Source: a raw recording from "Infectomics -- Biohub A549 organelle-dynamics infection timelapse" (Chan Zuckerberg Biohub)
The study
Live human A549 lung adenocarcinoma cells carrying a fluorescent organelle reporter are imaged over time on Mantis, a label-free and light-sheet microscope, either uninfected or infected with Zika or dengue virus (MOI 5).

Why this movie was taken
It is one of 12 uninfected control fields (wells B1 and B4) for comparison with the infected wells; this field is from B1 and received no virus or vehicle. Top panel: SEC61B, endoplasmic reticulum (green), light-sheet fluorescence. A viral sensor (magenta) is listed, but this well shows only background there, so its cells appear to lack it. Bottom panel: label-free phase of the same field, one plane. 50 frames, 30 min apart, from 4 h to 28.5 h after the other wells of the plate were infected (taking the archive's time as the first frame); 0.170 µm per pixel. Fluorescence is the archive's projection, which may not span the whole cell depth, shown at fixed contrast with gamma 0.7; the brightest parts can saturate. Bleaching, drift and focus are uncorrected. Fields of one well can overlap, so they are not independent replicates. The recording was not selected for any event.

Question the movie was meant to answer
Without virus, how do the endoplasmic reticulum signal and the cells' shape, number and position behave over about a day, if they change at all?

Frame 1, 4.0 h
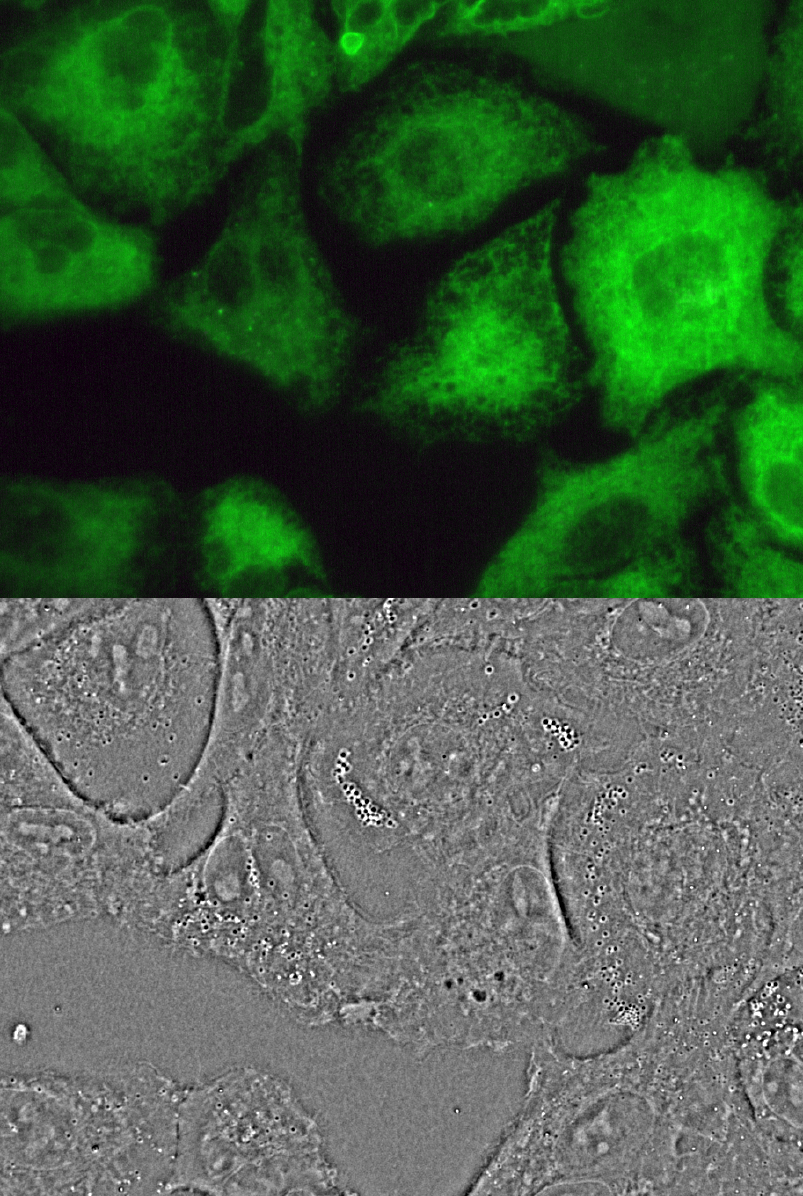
These A549 cells are adherent, lung-derived epithelial cells growing as an incomplete sheet, and their SEC61B reporter marks the endoplasmic reticulum (ER). SEC61B is a subunit of the channel through which new secretory and membrane proteins enter the ER, which is continuous with the nuclear envelope. Zika and dengue viruses are known to remodel this membrane into replication sites, so these virus-free cells show how much the ER, cell shape, number and position vary on their own over a day.

At the start the cells look healthy and interphase: they are spread flat, nuclei exclude most of the reporter, and phase shows intact nuclei with prominent nucleoli. The ER is densest around the nucleus, where stacked membranes probably merge into a haze, and opens into a fine network at the thin margins, clearest in the central triangular cell. Reporter level differs widely between neighbours, probably reflecting unequal expression as well as cell thickness. One cell beside the gap appears to hold two nuclei or one lobed nucleus. Many cells carry clusters of small refractile granules, probably lipid droplets, though lamellar bodies or other vesicles are possible without a label. Bare substrate leaves room for spreading, migration or division; no cell is visibly rounded for mitosis yet.

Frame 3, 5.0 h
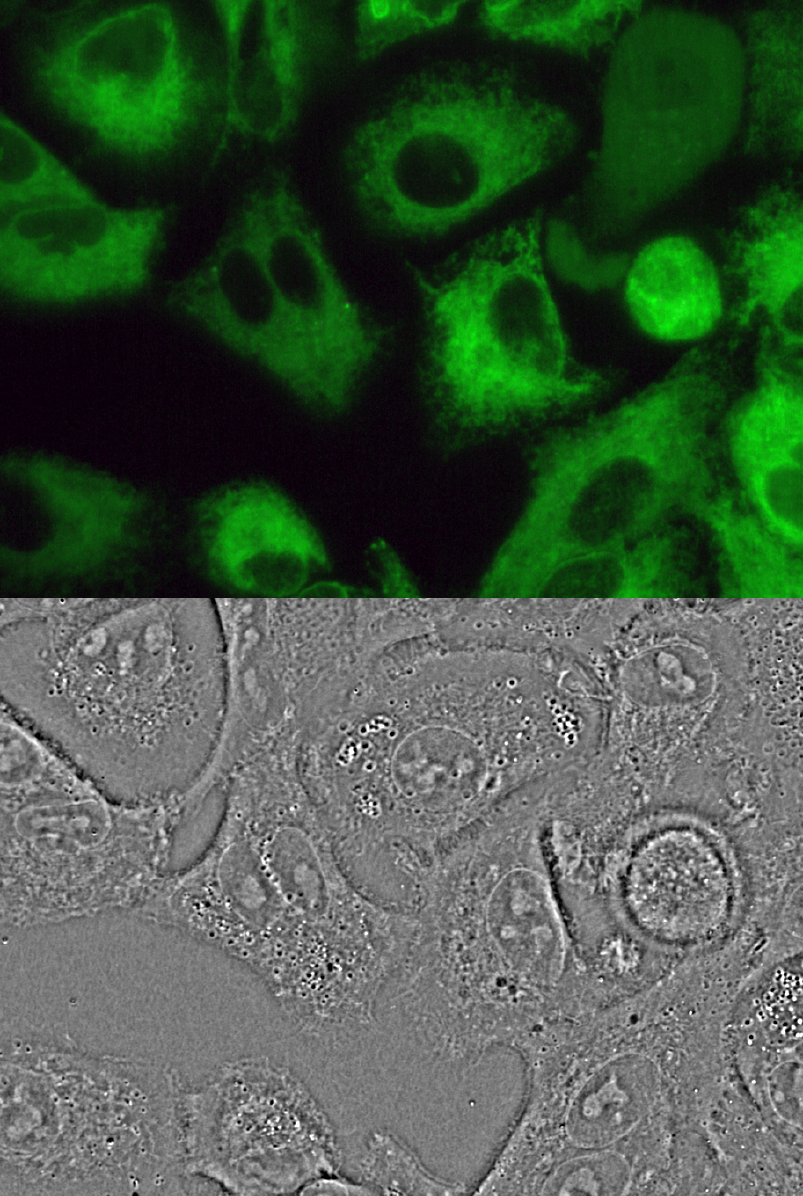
The cell with the strongest SEC61B signal, next to the triangular cell, has probably entered mitosis. It was still spread with a visible nucleus at 4.5 h, then within 30 minutes it pulled in to a compact sphere. Phase no longer shows its nuclear outline or nucleoli, as expected if the envelope has broken down, but no chromosome plate is resolved. Detachment or early death could also round a cell, so division or respreading must decide. Mitotic cells are known to round through cortical actomyosin tension and adhesion loss. A weakly labelled neighbour now reaches lobes toward the vacated space, probably using the freed substrate.

At the gap, the triangular cell put out a ruffling protrusion at 4.5 h and largely withdrew it by 5.0 h, so this edge is exploring without net advance. The cell left of it clearly holds two nuclei, not one lobed nucleus. Darker nuclei elsewhere probably reflect a focus shift rather than ER change.

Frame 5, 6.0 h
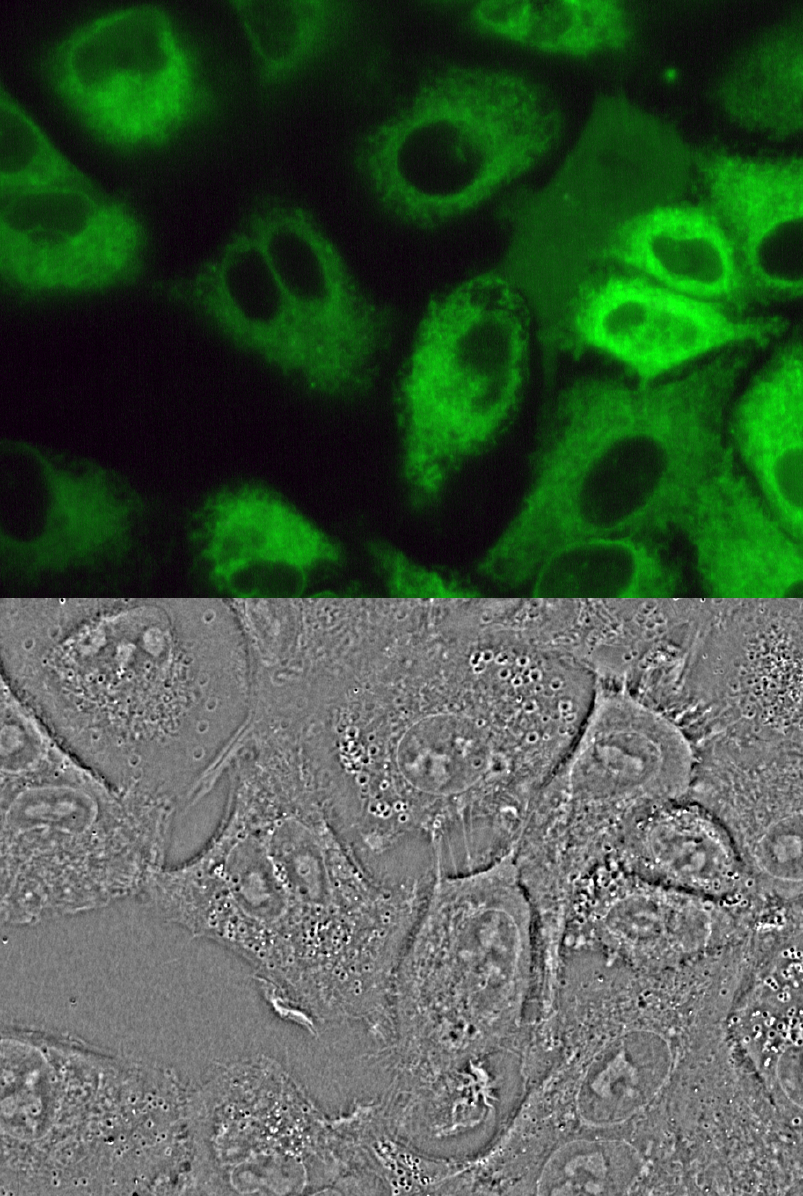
The rounded cell was mitotic: within 30 minutes, by 5.5 h, it had become two adjacent daughters, settling the earlier doubt about detachment or death. Each already had a nuclear area that excluded SEC61B, so ER membrane had probably rewrapped the chromosomes as the envelope reformed. By 6.0 h both had flattened and phase shows their nuclear detail again, so they are re-adhering. Both remain bright, as expected if they share the mother's ER. The lower daughter's nucleus looks uneven, perhaps lobed or overlain by ER.

The triangular cell has now moved into the gap, so its probing became net advance. It elongated, with a ruffling lamella ahead of its ER, while thin strands, probably retraction fibres, stretch behind it. ER probably follows as microtubules extend into the new margin. The weakly labelled cell filled in between this cell and the daughters, leaving similar fibres at its far edge. Its even signal, without network or nuclear shadow, may not represent ER.

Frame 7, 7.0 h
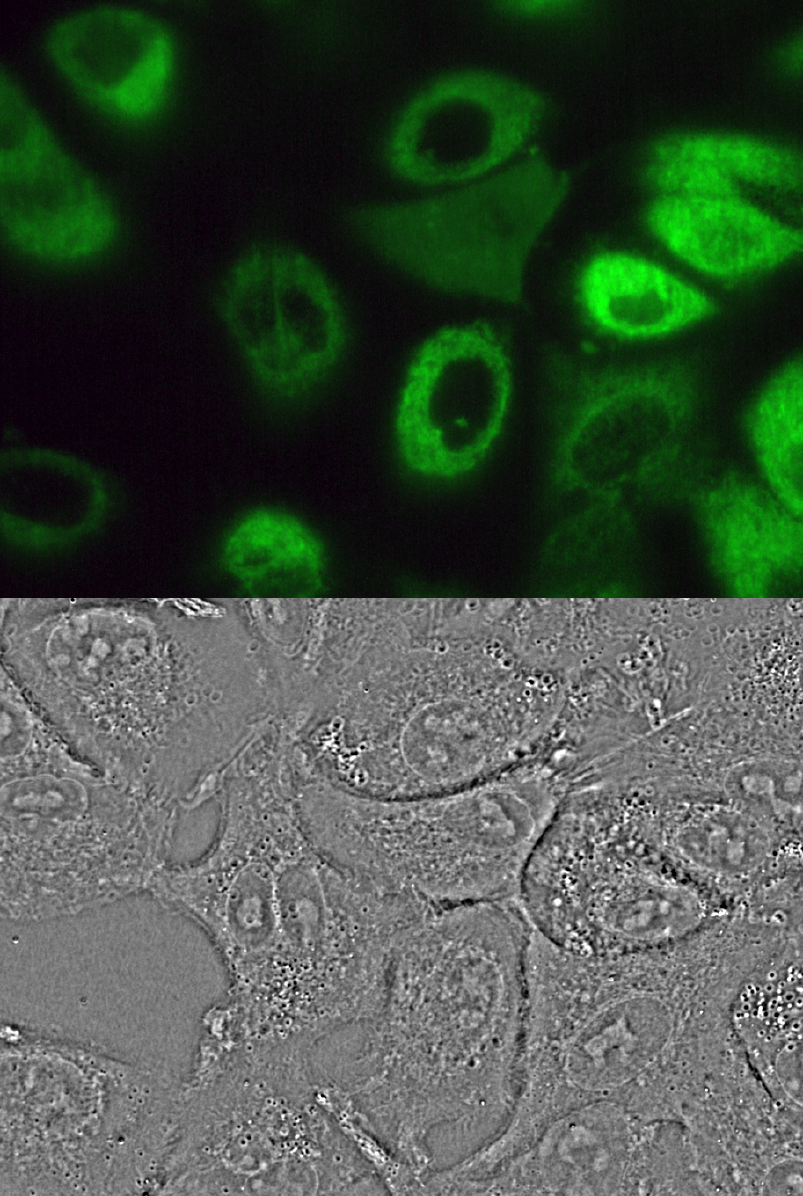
The sheet is closing its gap by migration and spreading, with no new division. The weakly labelled cell moved furthest: its nucleus travelled more than its own length toward the binucleate cell, and its rear edge detached, leaving long retraction fibres. This suggests front protrusion coupled to rear contraction. Its signal still fills the cell evenly, including over the nucleus seen in phase, which strengthens the view that it is not ER-confined.

The triangular cell lost its rear strands by 6.5 h and broadened, while the binucleate cell extended its lower margin, so together they covered most of the substrate between them. About half of the gap present at 4.0 h is now closed; one broad bare pocket remains beside the binucleate cell, on the side away from the triangular cell, with only slivers elsewhere.

The ER seems to have shrunk around nuclei at 7.0 h, but phase shows the cells still spread, so the abrupt field-wide loss of peripheral network fits a focal-plane shift. The lower daughter now shows one notched nucleus, making a lobe or overlying ER likelier than two nuclei.

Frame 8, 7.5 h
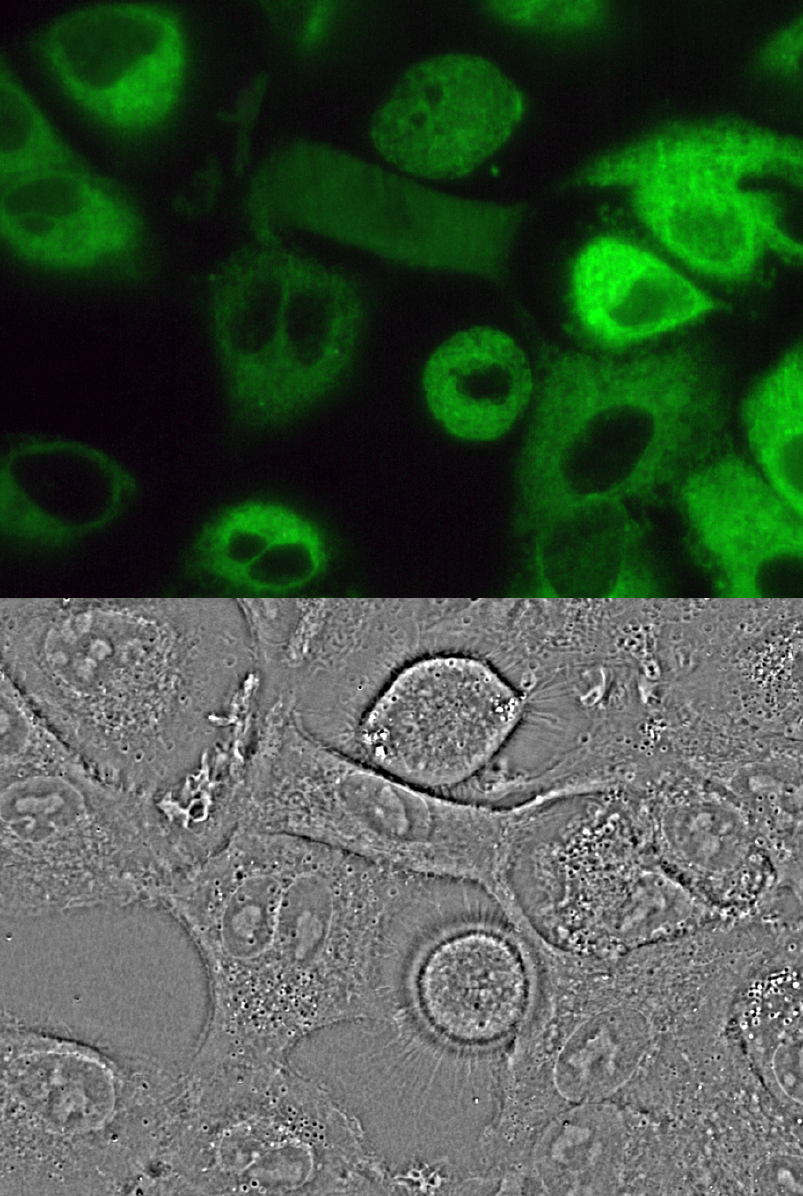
Two more cells have probably entered mitosis: the triangular cell beside the gap and the cell above the weakly labelled one. Both were spread at 7.0 h, but now phase shows bright, compact bodies without a nuclear outline or nucleoli. The triangular cell is a near-perfect sphere ringed by radial retraction fibres, which in other cells preserve adhesion sites and guide respreading. Its ER has closed around a small, irregular SEC61B-poor centre, probably the chromosome and spindle region after envelope breakdown. The upper cell is still drawn out at two ends, so it may be less fully rounded; its ER fills most of the imaged section, with no chromosome plate resolved.

Rounding has re-exposed substrate below the triangular cell, partly reversing the gap closure. The weakly labelled cell has stretched into a band between the upper and binucleate cells. Peripheral ER and crisp nuclear shadows have returned in many spread cells, supporting a focus shift at 7.0 h.

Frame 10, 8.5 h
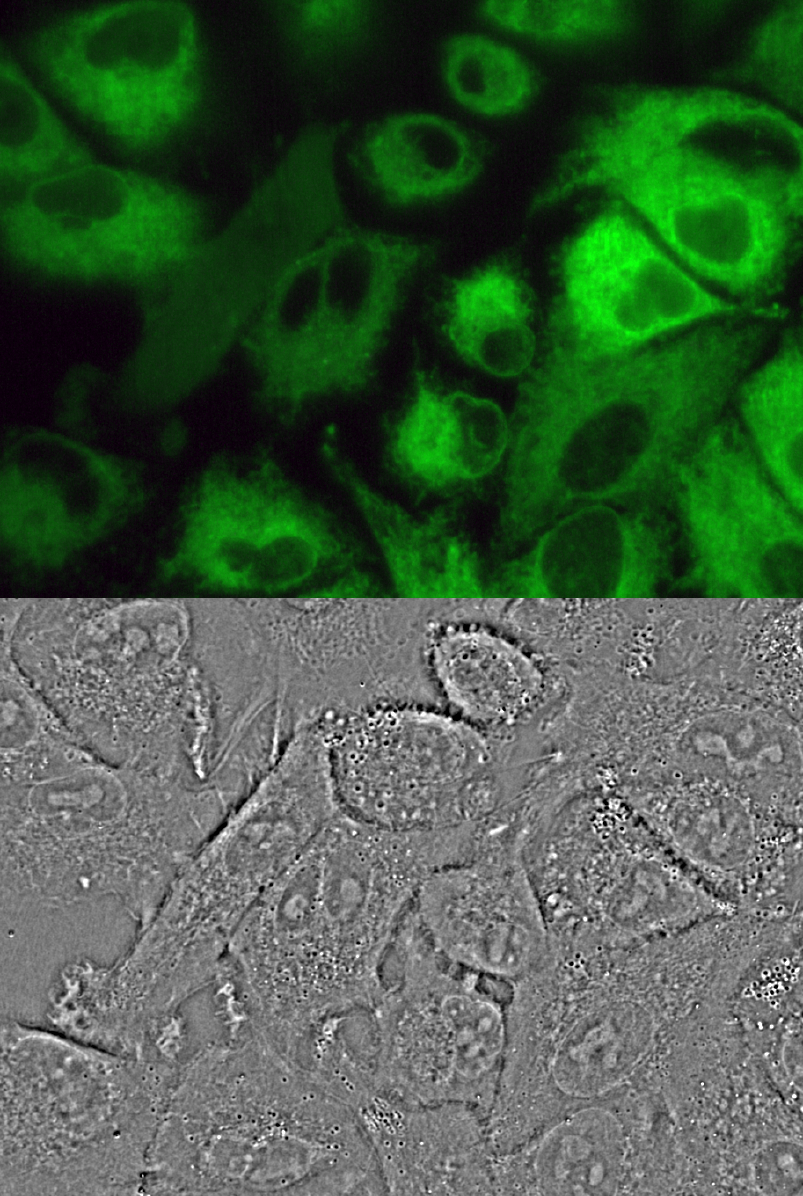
Both rounded cells have divided, confirming mitosis and making three divisions in 4.5 hours without virus. Each was a pair of daughters by 8.0 h, within 30 minutes of being seen rounded. The triangular cell's daughters already had small SEC61B-poor nuclear areas then. By 8.5 h they have flattened, their nuclei have enlarged behind clear SEC61B rims and phase shows nuclear detail, so the ER-continuous envelope has probably re-formed and nuclear import is expanding it. The lower nucleus contains curved reporter-positive lines, perhaps envelope folds. Their ER is massed to one side of each nucleus, with frayed network at the re-spreading edges. The upper pair recovers more slowly: one daughter is partly spread, the other still rounded.

The weakly labelled cell has turned: it let go toward the bright pair and stretched past the binucleate cell, its ruffled front extending into bare substrate. A labelled cell also sends a process into the pocket below the new daughters, so the substrate exposed by rounding is largely covered again.

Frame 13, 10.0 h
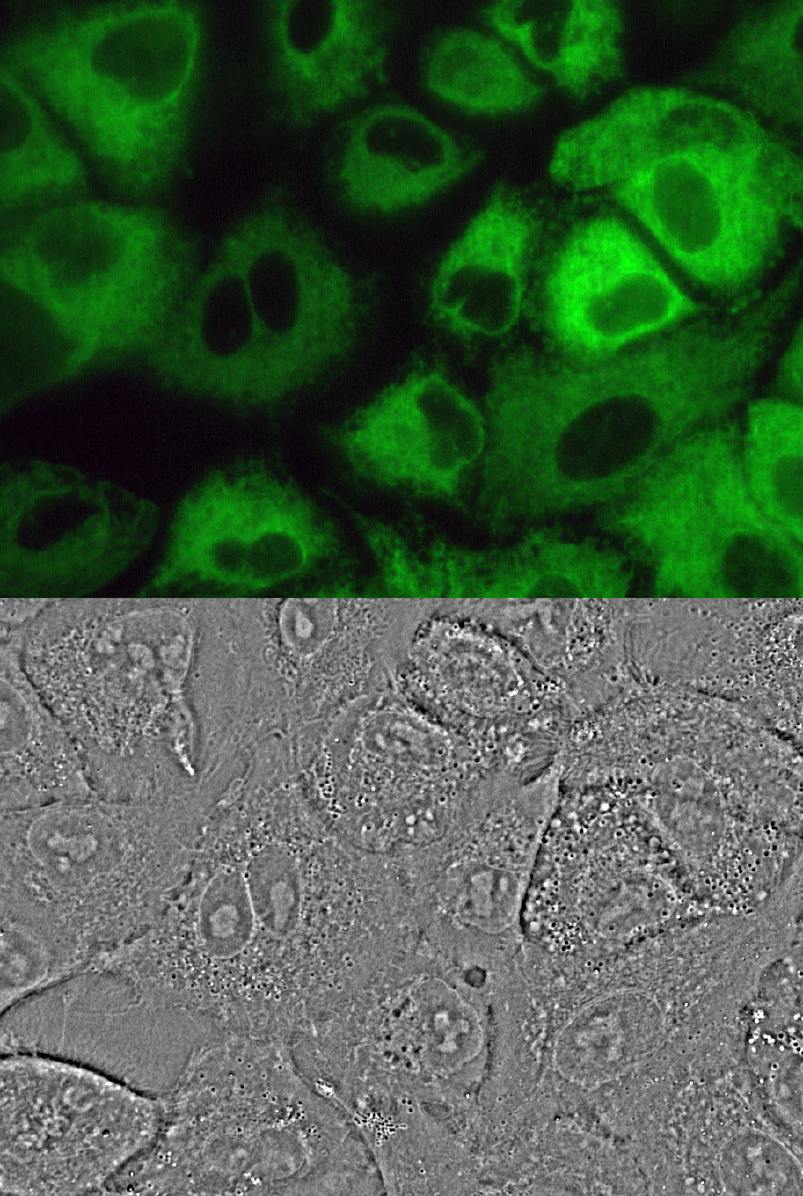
The daughter cells are rebuilding interphase nuclei and ER, with no completed new division. In the triangular cell's daughters, the nuclei have enlarged and the ER has spread toward the margins. The upper daughter's nucleus looked split by a SEC61B-positive partition at 9.0 and 9.5 h, but by 10.0 h this is an incomplete infolding, favouring a lobed nucleus over a separate micronucleus. The lower one has lost its internal lines, which fits envelope folds being smoothed as import swells the nucleus, though changing focus could contribute. The brightest pair's notched nucleus is now a smooth oval, again consistent with a lobe. The upper pair still lags: one daughter has flattened, while the other stays thick, with ER signal over its nucleus.

The weakly labelled cell released its rear by 9.0 h and moved quickly to the field's edge; the binucleate cell then shifted and spread into the vacated space. The process below the new daughters withdrew by 9.5 h. The cell at the lower gap edge has pulled back and thickened, reopening some substrate, and is probably entering mitosis: the smooth nuclear outline and nucleoli seen at 9.5 h are gone in phase, while its ER forms sheets around an irregular SEC61B-poor centre.

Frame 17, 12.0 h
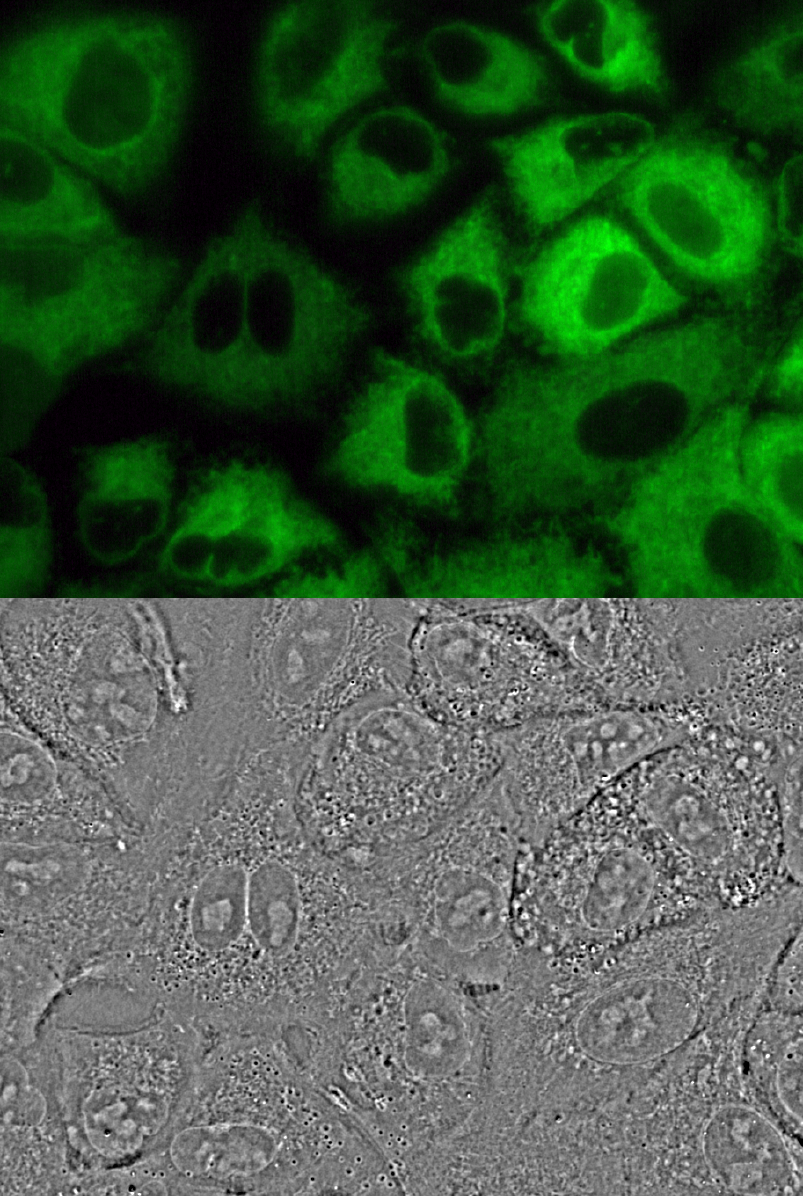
Two more cells have divided, one clearly and one probably, bringing the virus-free count to about five in eight hours. The flat cell above the bright pair was spread at 10.0 h, rounded up against the field's edge by 10.5 h, and by 11.0 h a compact daughter lay over the bright pair with a probable sister at the edge. That daughter's small SEC61B-poor nuclear area has since widened, although reporter-positive spots and folds remain, as in the earlier daughters; envelope regrowth probably drives this.

The thickened cell at the lower gap edge was probably in mitosis at 10.0 h: by 10.5 h two smaller cells of similar, weak SEC61B signal occupied its place, each with a narrow nuclear area, and by 11.5 to 12.0 h phase shows nucleoli in the fully visible one, behind a folded envelope. Its sister is cut off by the edge, so an incoming neighbour is not excluded, but the matching signal and shape favour division.

The lagging upper daughter regained a clear nuclear shadow by 10.5 h. The triangular cell's upper daughter still has an infolded nucleus, so its lobing is persisting rather than smoothing out.

